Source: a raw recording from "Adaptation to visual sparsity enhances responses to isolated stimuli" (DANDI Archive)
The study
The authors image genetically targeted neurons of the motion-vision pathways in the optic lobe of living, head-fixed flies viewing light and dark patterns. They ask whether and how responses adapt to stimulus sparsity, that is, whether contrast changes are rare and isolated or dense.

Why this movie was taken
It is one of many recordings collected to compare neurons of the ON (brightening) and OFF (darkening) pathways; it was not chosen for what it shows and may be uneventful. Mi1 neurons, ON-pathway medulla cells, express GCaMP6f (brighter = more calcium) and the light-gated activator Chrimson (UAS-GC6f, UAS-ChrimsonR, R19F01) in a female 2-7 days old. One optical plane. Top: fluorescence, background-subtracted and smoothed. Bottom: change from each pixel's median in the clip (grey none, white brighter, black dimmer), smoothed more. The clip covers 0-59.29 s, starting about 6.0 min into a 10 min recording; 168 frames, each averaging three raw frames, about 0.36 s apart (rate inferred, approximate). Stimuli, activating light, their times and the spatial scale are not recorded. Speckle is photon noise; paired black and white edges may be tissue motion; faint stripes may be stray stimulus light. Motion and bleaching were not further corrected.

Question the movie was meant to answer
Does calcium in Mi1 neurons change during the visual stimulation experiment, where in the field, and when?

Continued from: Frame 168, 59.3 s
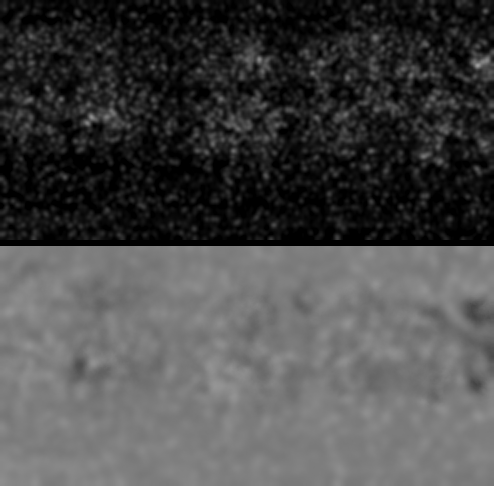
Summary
Mi1 neurons repeat across the medulla, one per column. Other work shows that brightening relieves L1's glutamatergic inhibition, depolarising Mi1, which then helps drive direction-selective T4 cells. Here GCaMP6f reported calcium changes in separate sets of columns, often through every visible layer at once, as expected if one depolarisation spreads along each cell. A central group and both ends of the neuropil were active early (to about 6 s). A broad but staggered rise followed from 7.5 to 9.6 s, and central activity faded by 17 s. From 22 to 37 s the end group, neighbouring strip, centre and opposite flank showed their strongest, most sustained activity, though with dips. A mostly quiet period (38-51 s) was broken by an end-group surge at 43-46 s. The strip surged at 52 s, the centre at 53-56 s, and nearly the whole field rose together at 54.0 and 58.2 s, with a weaker shared rise at 55.7 s. Bands of stray light crossed the field at 6.4, 21.3, 36.2 and 51.5 s, and calcium changed soon after each, so the display probably switched about every 15 s.

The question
Yes: calcium changes in Mi1, both locally and, at times, across the field. At 27.0 s, bright patches fill three tiers of the end group, both tiers of the strip and paired lower spots on the opposite flank, with a weaker central rise; at 49.3 s these same sites are near or below median. The field shifts sideways only slightly, and the staggered timing at 43-46 s and 52-54 s is hard to explain by bleaching, drift or focus alone. The 15 s timing, shared with a fly that lacks Chrimson, makes visual drive the likeliest cause of the main episodes. Blurring at about 7.1 s, 54.3-55.0 s and the end may alter the size of changes there. Dips below median are less secure, because in the centre they mostly match a resting level. Without a stimulus record the movie cannot identify the patterns shown, exclude some Chrimson or spontaneous activity, or show whether Mi1 adapts to sparsity.

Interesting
1. Responses differed between 15 s periods: staggered and fading after 6.4 s, sustained in a few columns after 21.3 s, mostly absent after 36.2 s, and partly synchronous about every 2 s after 51.5 s. Different contrast patterns could explain this. I am fairly confident of the timing, but not of what was shown. Aligning many flies to a logged stimulus would test it.

2. Neighbouring column sets changed their relationship: the end group and strip were active together at 22-37 s, but separately at 43-46 s and 52 s. Independent inputs, or lateral inhibition that varies, could explain this. I am fairly confident of the pattern, but not of its cause. Mapping receptive fields, then repeating with local inhibition blocked, would test it.

3. Columns between centre and strip rose mainly in the upper tier at 52.5-53.6 s, unlike the usual whole-depth response. Calcium could be controlled separately by layer, but a missed lower arbor is equally plausible, so confidence is low. Volumetric imaging with a calcium-independent red marker in sparsely labelled Mi1 cells would distinguish them.

